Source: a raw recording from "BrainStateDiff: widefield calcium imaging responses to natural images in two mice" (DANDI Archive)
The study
Two three-month-old mice viewed 78 natural images, 80 trials each, during widefield calcium imaging. The data were released for modelling single-trial responses together with the ongoing activity that precedes them.

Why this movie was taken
It is one of many recordings in this collection; its six trials were chosen at random. It shows the female, mouse2. Brightness reports population calcium as change from each trial's pre-image baseline: dark grey is near baseline, brighter is more, darker less. No single cells are resolved; brain area, indicator and spatial scale are not stated. Left: one trial. Right: mean of 31 other trials of the same image, same field and grey scale (-0.022 black to +0.105 white). Each trial has 20 frames before image onset and 8 from onset, 0.024 s apart. Trials start at 0, 0.67, 1.34, 2.02, 2.69 and 3.36 s; images 9, 30, 61, 52, 65 and 2 appear at 0.48, 1.15, 1.82, 2.50, 3.17 and 3.84 s. Jumps between trials are cuts, trials are not in recording order, and only about 0.2 s after onset is included. Data are preprocessed and enlarged from 92 to 300 px; orientation may be rotated or mirrored.

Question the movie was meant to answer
Does the calcium signal change after image onset, where and how soon, and how does a single trial compare with the average, before and after onset?

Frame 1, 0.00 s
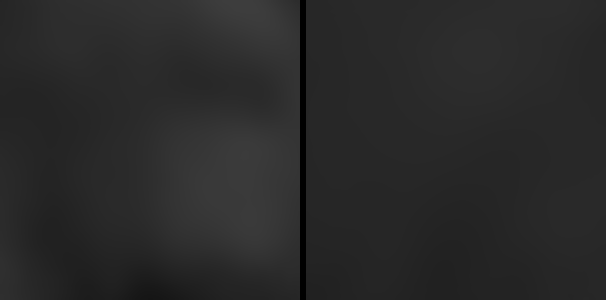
The tissue is the brain surface of an awake or resting mouse (her state is not given), most likely dorsal cortex, where each point pools calcium from thousands of neurons and their processes. When neurons spike, voltage-gated channels admit calcium, and the indicator reports this with a lag and a slow decay, so the signal is a smoothed trace of population firing. In the mouse visual system generally, an image drives retina, then thalamus, then visual cortex within several tens of milliseconds, and recurrent circuits spread and shape the response. That drive lands on activity the cortex is already generating, through arousal, movement and long-range input. The experiment asks how much of each response comes from the image and how much from this prior state.

No image is present yet; image 9 is due at 0.48 s. The single trial is nonetheless uneven: broad populations sit slightly above baseline beside others below it, the lowest at one edge of the field. The mean of 31 other trials is nearly flat and close to baseline, as expected if these fluctuations are not locked to the trial and cancel on averaging. Slow blood-volume changes or residual noise could contribute to the patches, and one frame cannot separate them from neural activity.

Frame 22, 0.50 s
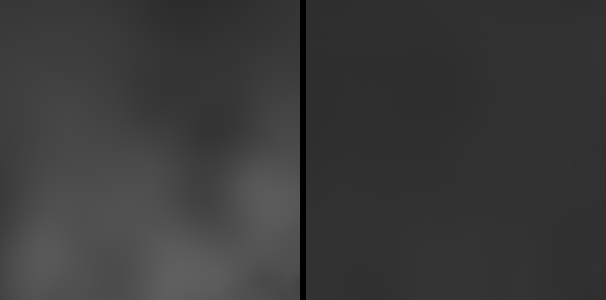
The cortex is rising in activity on its own schedule, and image 9 has probably not yet contributed. The image appeared only about one frame ago, less time than retina, thalamus and a lagging calcium indicator generally need. The rise also started earlier: by 0.43 s populations on one side were already above baseline while a neighbouring patch stayed low, and by 0.50 s most of the field has climbed, with that patch partly filled in.

Before this, depressed activity occupied first one side of the field and then, by 0.34 s, the other, as expected if groups of neurons share fluctuating excitatory and inhibitory drive, perhaps set by arousal or movement. Patches that reorganise within about 0.1 s make slow blood-volume change a weaker explanation, though heartbeat pulsation or noise remains possible. The 31-trial mean lifts only slightly and evenly, so most of this surge belongs to this trial. The image will therefore arrive on an already rising cortex.

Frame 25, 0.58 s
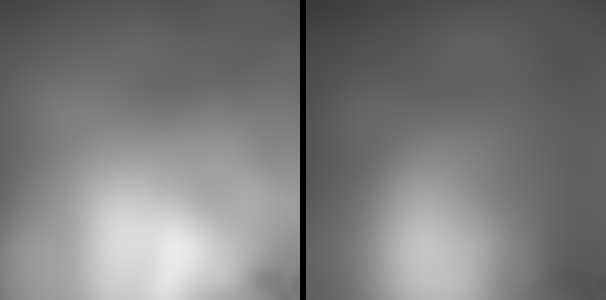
The image has now reached cortex: one population begins a strong calcium rise about 50 ms after onset, and by 0.58 s it is the most active tissue in the field. The 31-trial mean rises at nearly the same place and time, which identifies this as image-locked drive that averaging preserves. Its latency fits the retina–thalamus–cortex route, so this focus is probably visual cortex, perhaps primary, though the area is not stated.

Activity starts near one edge of the field and expands inward and sideways within two frames, while surrounding tissue rises more weakly in both trial and mean. Recurrent and inter-areal connections probably recruit those neighbours, although light scatter and smoothing could widen the focus.

The single trial responds more strongly and broadly, with its brightest point to one side of the mean's centre. Since this cortex was already above baseline at 0.50 s, part of the excess is probably ongoing activity adding to the evoked response; one trial cannot exclude a change in gain.

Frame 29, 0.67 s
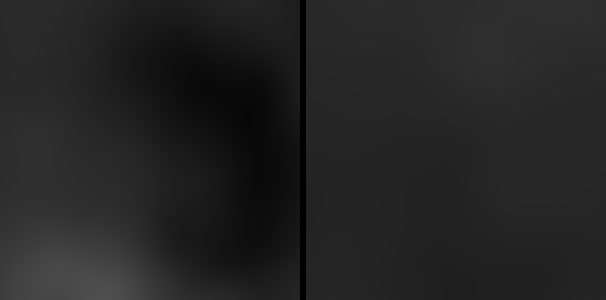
The image-evoked response peaks and begins to subside before the trial ends. The focal population is most active at 0.60 s, about 0.12 s after onset, in both the trial and the mean, then falls by 0.65 s. Meanwhile the mean response extends inward as a band that stays raised while the focus declines, so image-locked activity reaches more distant tissue, probably through lateral or inter-areal connections. Inhibitory interneurons and adaptation probably curtail the initial volley. A fall this fast suggests a fast indicator or temporal filtering, since many calcium indicators decay more slowly.

In the single trial, cortex far from the focus dims by 0.62 s as the mean there rises, consistent with its extra activity being partly a passing ongoing surge.

The 0.67 s frame opens a different trial, 0.48 s before image 30, so the sudden drop is not response decay. The mean is again flat near baseline, while this trial has a depressed band along one side and a modestly active patch near the earlier focus: a different starting state.

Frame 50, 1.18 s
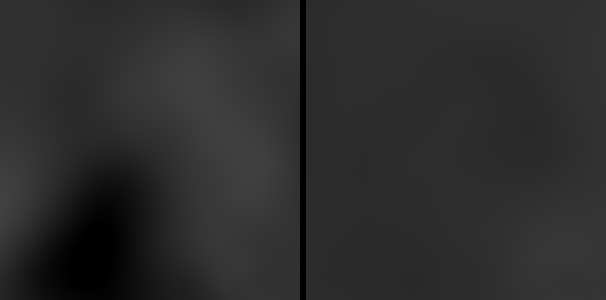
The cortex where the average response to image 9 was strongest has swung from near baseline to strongly depressed, so image 30 reaches it in nearly the opposite state. The image has been on for only about one frame, so it did not cause the depression. Populations along that edge stay raised until about 0.84 s, then fall in two steps. A first trough in one corner reaches the display's black limit at 0.96 s and has largely refilled by 1.03–1.06 s; a second, deeper one then forms, displaced inward and sideways, and is near black from 1.10 s. Meanwhile the depressed band on the other side recovers and becomes modestly active.

Two separate dips about 0.2 s apart, in neighbouring tissue, suggest excitation being withdrawn from one group of neurons after another while others are recruited, perhaps through network rhythms or shifting arousal, although blood-related signals remain possible. Because baseline is this trial's own pre-image level, the early activity makes the later troughs look deeper. The 31-trial mean stays nearly flat, so the swing belongs to this trial. Whether the coming response is weaker, or simply starts lower, is the test ahead.

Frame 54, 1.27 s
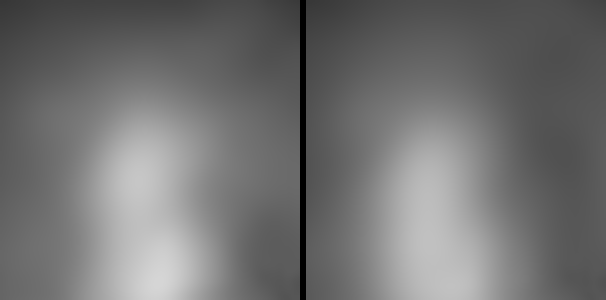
Image 30 drives a full response despite the preceding trough: the cortex goes from below baseline to about the mean's level, slightly above it at two foci. The mean first rises at 1.20 s, about 50 ms after onset, as a band strongest at an inner patch and weaker toward the edge, which catches up over the next two frames. In this trial the trough is still near its deepest at 1.18 s and refills to about baseline at 1.20 s, the same frame in which the mean rises; a distinct response focus follows at 1.22 s. Edge activity in both then grows steeply until 1.25 s and more slowly afterwards.

The early state therefore does not simply carry through as a smaller peak. The trough covered much of the eventual response band, and even its darkest tissue has reached nearly nine-tenths of the mean's rise above baseline by 1.27 s. The refilling coincides with image-locked drive, so arriving excitation probably overrode the depression or recruitment was stronger; a trough ending by chance in that frame remains possible.

This trial's band separates into an inner focus and a stronger one at the edge, while the mean stays more continuous. These could be two visual areas or two parts of one retinotopic map. Weaker activity across surrounding cortex rises in both, so much of that spread is image-locked.

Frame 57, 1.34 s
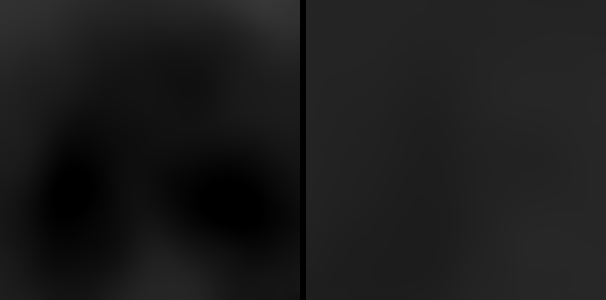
The response to image 30 crests near 1.30 s, about 0.15 s after onset, then starts to subside unevenly across the cortex. In this trial the inner focus keeps gaining until 1.30 s while the edge focus has levelled off; by 1.32 s both fall, the edge more steeply. The mean also fades more at the edge, so the difference in timing is largely image-locked. As with image 9, activity outlasts the edge peak further inward. But here the mean's first rise was strongest at an inner patch, with the edge rising in the same frame, so simple edge-to-inward travel does not fit; longer local recurrent excitation, or weaker inhibition, is a plausible alternative.

At 1.34 s a different trial begins, 0.48 s before image 61. Two populations flanking the usual response band are strongly depressed, reaching the display's black limit, so their true depth is hidden. The near-flat mean shows that this state belongs to the trial: a third distinct starting condition.

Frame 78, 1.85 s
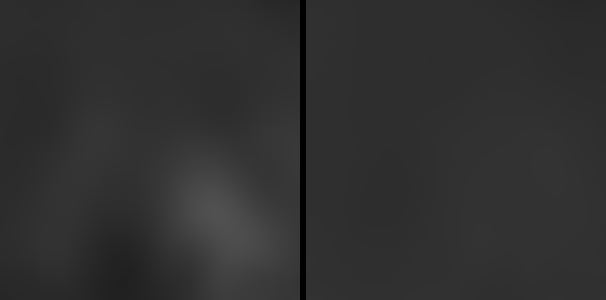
The cortex climbs out of its deep trough within about 0.15 s, well before image 61, so this recovery is internally driven. One depressed population has largely refilled by 1.44 s while the other lags, and by 1.51 s both are slightly above baseline. Recovery across nearly the whole field suggests shared excitatory drive returning, perhaps a rebound from a brief quiet phase, though haemodynamics or artefact could contribute.

Activity then keeps shifting. Tissue along the far edge dips almost to the display's black limit at 1.54 s and recovers by about 1.58 s; a modest field-wide rise follows at 1.61 s and another near 1.70 s; by 1.78 s the cortex is close to baseline apart from a shallow trough at the opposite edge. The later-recovering population is then again the most active tissue, already distinct at 1.82 s in the onset frame itself and still so at 1.85 s. It therefore began before the image could act, and the 31-trial mean shows no matching focus: this is another spontaneous upswing, at a site also raised at 1.58–1.68 s. The evoked volley may arrive on locally raised activity. The mean itself drifts up slightly from just below baseline, a small trend shared across trials.

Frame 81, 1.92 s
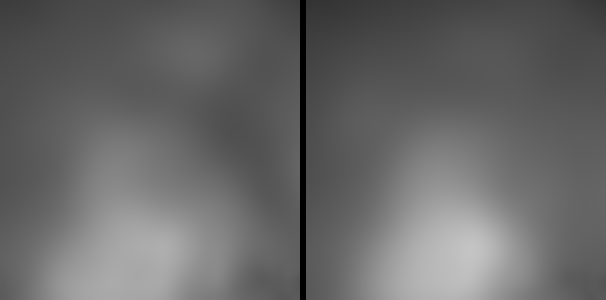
Image 61 now drives visual cortex, and the response does not build on the spontaneous upswing beside it. The 31-trial mean first rises near the edge at 1.87 s, again about 50 ms after onset, then climbs steeply and spreads inward through 1.92 s. In this trial the pre-existing focus still dominates at 1.87 s while the neighbouring trough fills. By 1.90 s, activity in the former trough is overtaking it, and by 1.92 s the old focus is only a flank of the response.

The trial's peak lies close to the mean's but is weaker, with activity spread more broadly to the side. Prior activity therefore did not simply add. The upswing was probably fading, or local inhibition or adaptation limited recruitment there; the lower peak may also reflect its start from a trough.

A distant patch also rises, clearly in the trial and faintly in the mean, so it is probably partly image-locked, perhaps another connected area.

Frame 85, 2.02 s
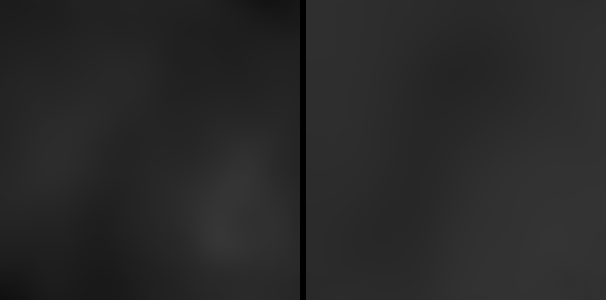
The response to image 61 crests at 1.94–1.97 s, about 0.12–0.15 s after onset, and is fading by 1.99 s. This trial stays below the mean near the edge, but an inner arm of tissue keeps gaining until about 1.97 s and fades little afterwards, while the edge focus in the mean drops clearly. Prolonged inner activity has now followed all three images, which favours a regional difference in recurrent excitation or inhibition over chance in one trial.

The earlier spontaneous focus remains only a weak flank, separated from the inner arm by less active cortex. The trial's weaker peak is therefore not just a delay within this window, although lower local drive or a different arousal state could each explain it. The distant patch dissolves into a broad rise that the mean shares, so its sharp focus was probably trial-specific.

At 2.02 s a new trial starts, 0.48 s before image 52, with cortex mostly near or slightly below baseline: a quieter starting state than the last.

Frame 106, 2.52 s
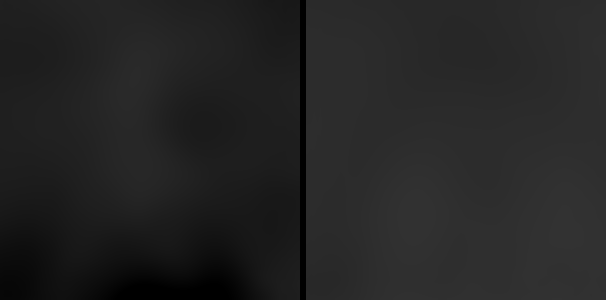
This cortex stays quiet for most of the pre-image period, then loses activity just before image 52 arrives. Until about 2.18 s its populations remain near baseline. Weak, brief fluctuations follow: a shallow depression inside the field at 2.26 s has gone by 2.35 s, while tissue along one edge is slightly raised. Over this stretch the whole field also flickers faintly about every 0.08 s; so uniform and regular a beat is probably the heart's pulsation or a shared artefact rather than firing (other widefield work filters above 7 Hz to remove heartbeats, PMC6510533). The raised edge then reverses, with a trough visible by 2.45 s that reaches the display's black limit by 2.47 s and is widest at 2.50 s, as most of the field also falls below baseline.

The trough bottoms in the onset frame, so the image did not start it, and by 2.52 s its tissue has just begun to turn upward. A brief withdrawal of shared excitation, or a spreading rise in inhibition, is plausible for a trough this local; haemodynamics or movement artefact could also contribute.

The 31-trial mean sags slightly by 2.35–2.45 s and recovers by 2.52 s. The evoked volley will therefore meet cortex at the bottom of a deep trough, much as image 30 did.

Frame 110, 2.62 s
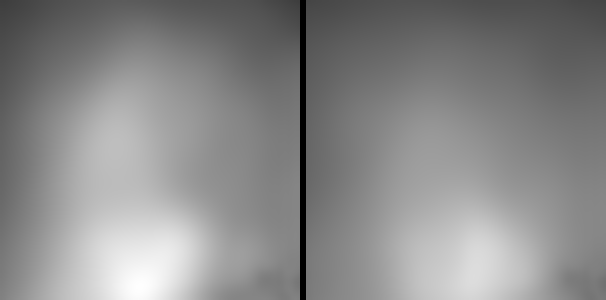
Image 52 turns the most depressed cortex into the most active: within about 0.1 s the edge tissue goes from the display's black limit to nearly its white limit, so the deep trough at onset did not blunt the response. The 31-trial mean rises at 2.54 s, again about 50 ms after onset, as an inner band and an edge focus. This trial begins at the same time, with a similar layout and an equal first step at the edge, but from a lower start, and still trails at 2.57 s. It overtakes the mean by 2.59 s and keeps climbing steeply to 2.62 s while the mean slows.

Its peak also lies to one side of the mean's focus, although both sites had been about equally depressed, so trough depth does not explain where the excess falls. Its inner arm exceeds the mean too. Rebound excitation could be adding to the visual volley, or a brief quiet phase may have let synapses and neurons recover from adaptation. Higher arousal is another possibility. Since image 61 also met a trough, though a shallower one, yet peaked below its mean, low starting activity alone does not predict response size.

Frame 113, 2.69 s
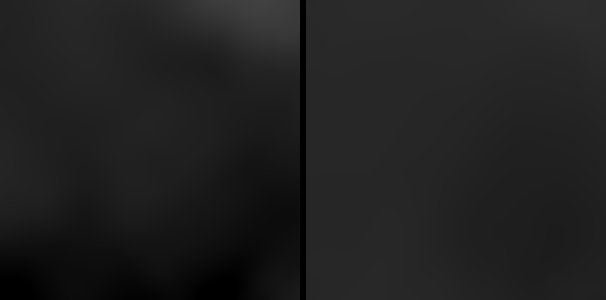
The cortex sustains its response to image 52 longer than average as well as exceeding it. In the 31-trial mean, the edge focus is already falling after 2.62 s, about 0.12 s from onset. In this trial the same region gains slightly until 2.64 s, touching the display's white limit, and has barely declined by 2.66 s, so the gap widens. A brief rebound at volley arrival would not easily explain this alone. Prolonged recurrent firing, weaker or later inhibition, or a longer ongoing upswing under the evoked response are plausible, and these signals cannot separate them.

The inner arm extends slightly further inward and stays active in both trial and mean while the mean's edge fades, now after a fourth image, which strengthens the case for a regional difference in response duration.

At 2.69 s another trial begins, 0.48 s before image 65. Most of its cortex is below baseline, with edge populations at the black limit and a modestly active patch in the far corner. The mean sits only slightly below baseline, so this depressed state is mostly trial-specific.

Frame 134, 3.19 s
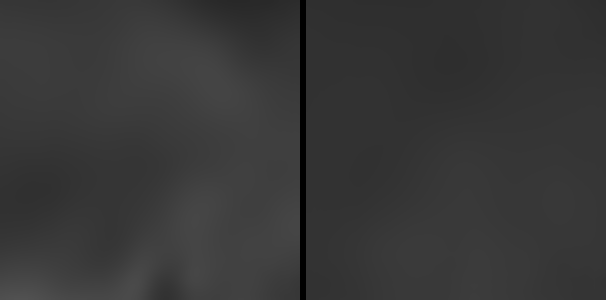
The cortex switches from a sustained low state to a raised one before image 65 appears at 3.17 s, so this shift is internally driven. Calcium recovers slowly until 2.95 s, then climbs above baseline across nearly the whole field by 3.02 s and crests at 3.07 s, when the previously deepest edge populations are the most active. The surge then wanes over the next 0.1 s. The far corner does the reverse, from modestly active to a trough, which argues against a purely uniform artefact.

Shared excitatory drive returning, perhaps with arousal or movement, could recruit so much tissue within about 0.1 s, though haemodynamics or movement artefact could contribute. Because baseline comes from this same pre-image period, the later surge makes the opening "depressed" state look deeper than it may have been.

By 3.19 s, one frame after onset, the edge activity has largely subsided and split into patches. The 31-trial mean only wavers, ending slightly above baseline, so along much of the edge trial and mean now differ little. The visual volley will thus meet cortex whose surge is mostly spent, a contrast with the deep trough that met image 52.

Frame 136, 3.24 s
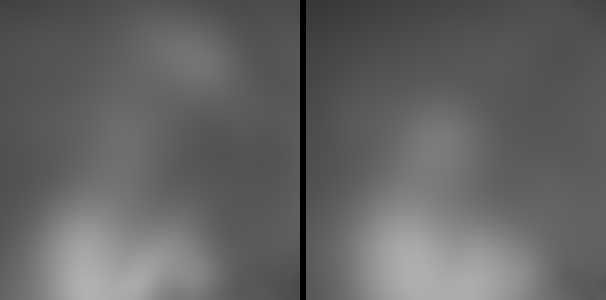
Image 65 now drives visual cortex to about the same level in this trial as on average. In the 31-trial mean, two edge foci and an inner patch all rise by 3.22 s, again about 50 ms after onset, then climb steeply together by 3.24 s. Their near-simultaneous start argues against slow edge-to-inward travel and fits parallel thalamic input or fast inter-areal relay.

This trial reproduces both edge foci, but its inner arm is weaker and more diffuse than the mean's distinct patch. The pre-image surge had already subsided to about the mean's level at both edge foci by 3.19 s, so little excess was left there to sum with the volley; partial adaptation or inhibition left behind by the surge could explain the weaker inner arm.

A distant population does exceed the mean: tissue slightly active at 3.19 s strengthens into a clear patch by 3.24 s, with no counterpart in the mean. It is probably ongoing activity, perhaps amplified by the image.

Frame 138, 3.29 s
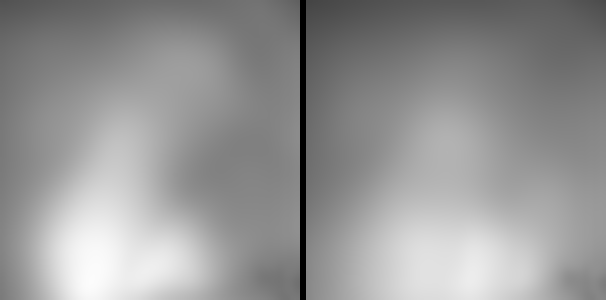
The response to image 65 now outgrows its average, but only about 0.1 s after onset. Both responses climb steeply to 3.26 s, then the 31-trial mean slows while this trial keeps rising, with one edge focus almost at the display's white limit by 3.29 s. The inner arm, weaker than the mean's patch at 3.24 s, nearly catches up by 3.26 s and then exceeds it, joining that focus.

An excess this late is hard to explain as leftover starting activity simply added to the volley, since trial and mean began almost level at the edge foci. Stronger recurrent excitation, weaker inhibition or a renewed ongoing upswing is more likely. The excess is also selective: the mean shifts its peak to the second edge focus, while this trial favours the first; cortex flanking the first exceeds the mean, and cortex beyond the second stays below it.

The distant patch still gains but loses distinctness as surrounding tissue rises in both trial and mean. Image 52 met a deep trough and image 65 a nearly spent surge, yet both responses exceeded their means, so starting level alone remains a poor predictor.

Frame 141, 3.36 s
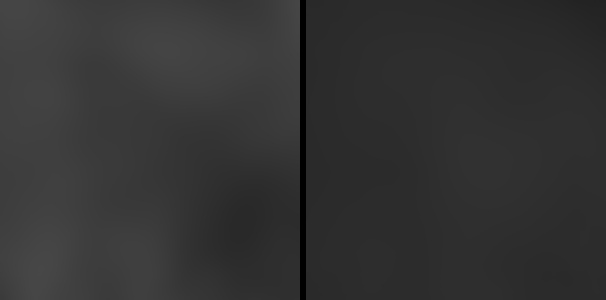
The cortex keeps responding to image 65 after the average response has turned down, much as it did for image 52. In the 31-trial mean, both edge foci are already fading at 3.31 s, about 0.14 s after onset, and drop clearly by 3.34 s. In this trial the edge populations hold or keep gaining: the main focus passes the display's white limit from 3.31 s, hiding its true peak, and by 3.34 s the saturated tissue has widened toward the second focus, which has levelled off. Recurrent excitation that inhibition is slow to curb, or a renewed ongoing upswing, could sustain this.

The inner arm crests at 3.31 s and is essentially level by 3.34 s while the edge still holds. Longer inner activity, seen after earlier images, fits this mean, where the inner patch loses less than the edge, but cannot be judged in this trial, because neither region has clearly declined before the window ends and the edge is saturated.

At 3.36 s the final trial opens, 0.48 s before image 2, with most cortex modestly above baseline, one side near or slightly below it, and a flat mean.

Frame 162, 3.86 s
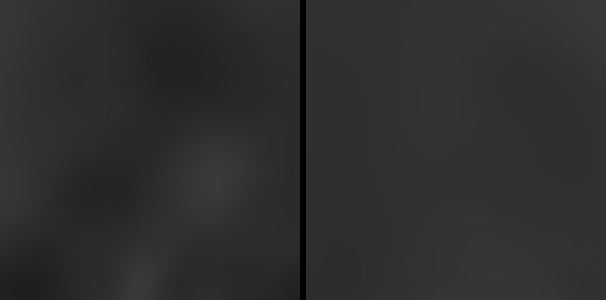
The cortex passes through a brief, nearly field-wide low and recovers before image 2 appears at 3.84 s, so ongoing activity drives this swing. The raised opening state has faded to near baseline by 3.46 s. Central populations then sink by 3.60 s while those along one edge stay slightly active, but by 3.70 s that edge has become the deepest trough, almost at the display's black limit. By 3.79 s most tissue has refilled and an oblique band is modestly active, while one corner lags.

Withdrawal and return of shared excitation could explain this, perhaps through an arousal shift or slow network rhythm; haemodynamics or movement artefact could contribute. By 3.86 s, one frame after onset, the band has split into two weak foci beside shallow troughs, with no clear evoked response yet.

The 31-trial mean shows no matching trough. It drifts from slightly below to slightly above baseline, starting before onset, as before image 61. The volley will meet patchy, near-baseline cortex that has just recovered.

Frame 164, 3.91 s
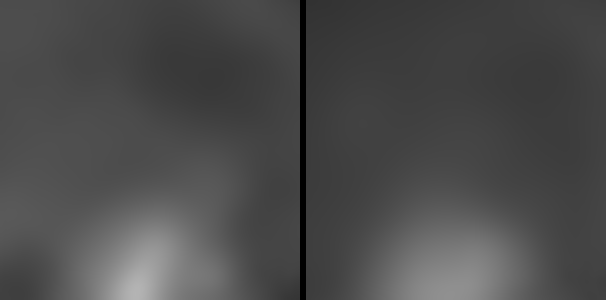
Image 2 now drives visual cortex, and the response grows out of one of the two weakly active foci but largely bypasses the other. The 31-trial mean first rises clearly at the edge at 3.89 s, again about 50 ms after onset, then climbs steeply and widens inward by 3.91 s. In this trial the edge focus rises at the same time and becomes the peak, higher and narrower than the mean's, with a weaker shoulder beside it. The inner focus gains only modestly and ends as a faint flank.

Prior activity therefore mattered, at most, where thalamic or inter-areal input also arrived: neurons there were perhaps already closer to threshold. Coincidence is possible, since the mean peaks nearby anyway.

Much of the surrounding cortex rises in both, more in this trial, so a renewed ongoing upswing may be adding to image-locked spread. The trough next to the response fills, while the lagging corner stays relatively low, so recruitment is uneven.

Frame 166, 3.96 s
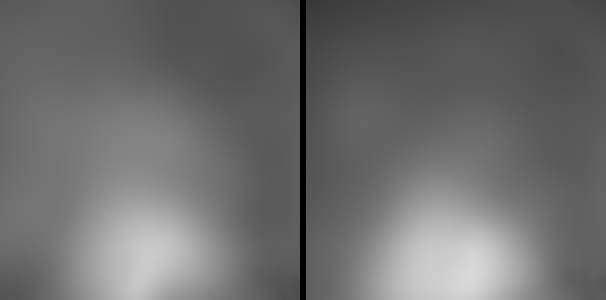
The response to image 2 starts ahead of its average and then loses that lead, the reverse of images 52 and 65. In this trial the edge focus gains until 3.94 s, about 0.1 s after onset, then almost levels off. The 31-trial mean climbs steeply, nearly catches up by 3.94 s and has a higher, wider peak by 3.96 s. The early lead fits neurons already near threshold, or leftover activity adding to the first volley; earlier inhibition, adaptation or weaker recurrent excitation could then have limited growth.

This trial's peak also broadens inward and sideways, so the narrow early focus gives way to a layout closer to the mean's, though the former inner focus stays only a flank.

Further inward, a broad population exceeds the mean, probably image-locked spread plus an ongoing upswing. The mean develops a faint distant patch by 3.94 s that persists, suggesting a connected area is recruited; in this trial the broad rise there hides any distinct match.

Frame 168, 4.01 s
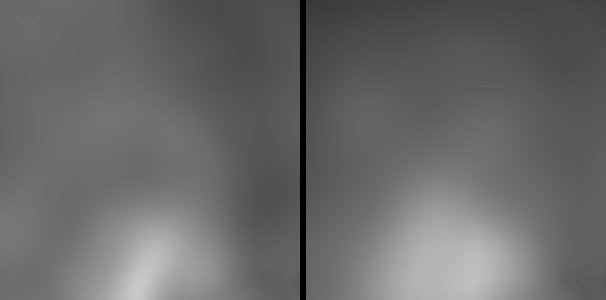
The response to image 2 passes its crest, but this trial gets one last lift first. At 3.98 s, about 0.14 s after onset, the narrow edge focus rises again and overtakes the 31-trial mean, which is already turning down, and at 4.01 s its core is fading but still above the mean there. Broad inner tissue and the lagging corner rise in the same frame and much of this falls back by 4.01 s, with no counterpart in the mean. A brief ongoing surge may have ridden on the evoked response, but a field-wide rise and fall within two frames also resembles the uniform, roughly 12–13 Hz flicker seen before images, probably heartbeat pulsation or another shared artefact, which could account for part of the lift.

By 4.01 s the flanks have faded around a narrow, still active core, where recurrent excitation may persist longest. The mean declines over its whole broad focus while its weak inner activity changes little. Across these six trials, image-locked calcium rises began consistently about 50 ms after onset, while amplitude, extent and duration varied in ways starting level alone did not predict.

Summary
Mouse cortex, probably including visual areas, turns retinal and thalamic input into population firing, reported here as calcium, on top of activity it already generates. Before each image, single trials waxed and waned over large territories: a surge before image 9 (0.43–0.50 s), two successive troughs before image 30 (0.96 and 1.10–1.18 s), a deep trough recovering by 1.51 s, a fall just before image 52 that bottomed at onset (2.45–2.50 s), and a low-to-raised switch cresting at 3.07 s. The 31-trial means stayed near baseline. A fainter field-wide flicker of about 12–13 Hz in single trials is probably heartbeat or another shared artefact.

About 50 ms after each onset, image-locked activity rose at an edge focus, usually with an inner patch, then spread or strengthened to a crest at about 0.12–0.15 s. Means were declining by the end of the window. Recurrent excitation probably extends this volley, and inhibition and adaptation probably curtail it. Image 61's response stayed below its mean (1.92–1.99 s). Responses to images 52 and 65 outgrew and outlasted theirs (2.59–2.66 and 3.29–3.34 s). Image 2's lead over its mean was lost by 3.96 s and regained at its core (3.98–4.01 s).

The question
Partly answered. Calcium clearly rises after every image: means are near baseline one frame after onset (2.52 s), rise by about 50 ms (1.20, 1.87, 2.54, 3.22, 3.89 s), and are strong by 0.12 s (1.27, 3.29 s). The rise centres on one edge and an adjoining inner band, with weaker surrounding activity to which light scatter may contribute. Before onset, single trials fluctuate while means are nearly flat, partly because of baseline subtraction and averaging. Afterwards trial and mean share timing and approximate location, but differ in amplitude, layout and duration.

Latency is limited by 0.024 s sampling and unknown filtering. Area, full decay, statistical reliability and the cause of trial differences remain unresolved.

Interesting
1. Late growth varied in ways starting level did not explain. Image 52 met a deep trough and image 65 edge foci already back near the mean's level, yet both responses outlasted their means. State-dependent recurrent gain or weak inhibition could explain this, as could a coincident ongoing upswing; in other mouse widefield work, ongoing and evoked activity add (PMC6510533). Low confidence, from two trials. Test: across all trials, predict early and late responses from pre-image level, slope, pupil and running; then manipulate inhibitory interneurons.

2. Inner tissue often outlasted the edge, and mean layouts differed between images (inner band at 1.27 s, edge-dominated at 3.29 s). Different visual areas or retinotopic positions could do this. Moderate confidence for the means; the single trial of image 65 could not show it, as its edge saturated and had not declined. Test: retinotopic mapping, shifted images and local electrophysiology.

3. Broad troughs refilled within about 0.1–0.2 s without an image (1.34–1.51, 3.70–3.79 s). Brief quiet phases of cortical networks are possible; their patchiness sets them apart from the uniform flicker. Low confidence, since haemodynamics or movement could contribute. Test: simultaneous field potentials, a calcium-independent reference channel and video of the mouse.

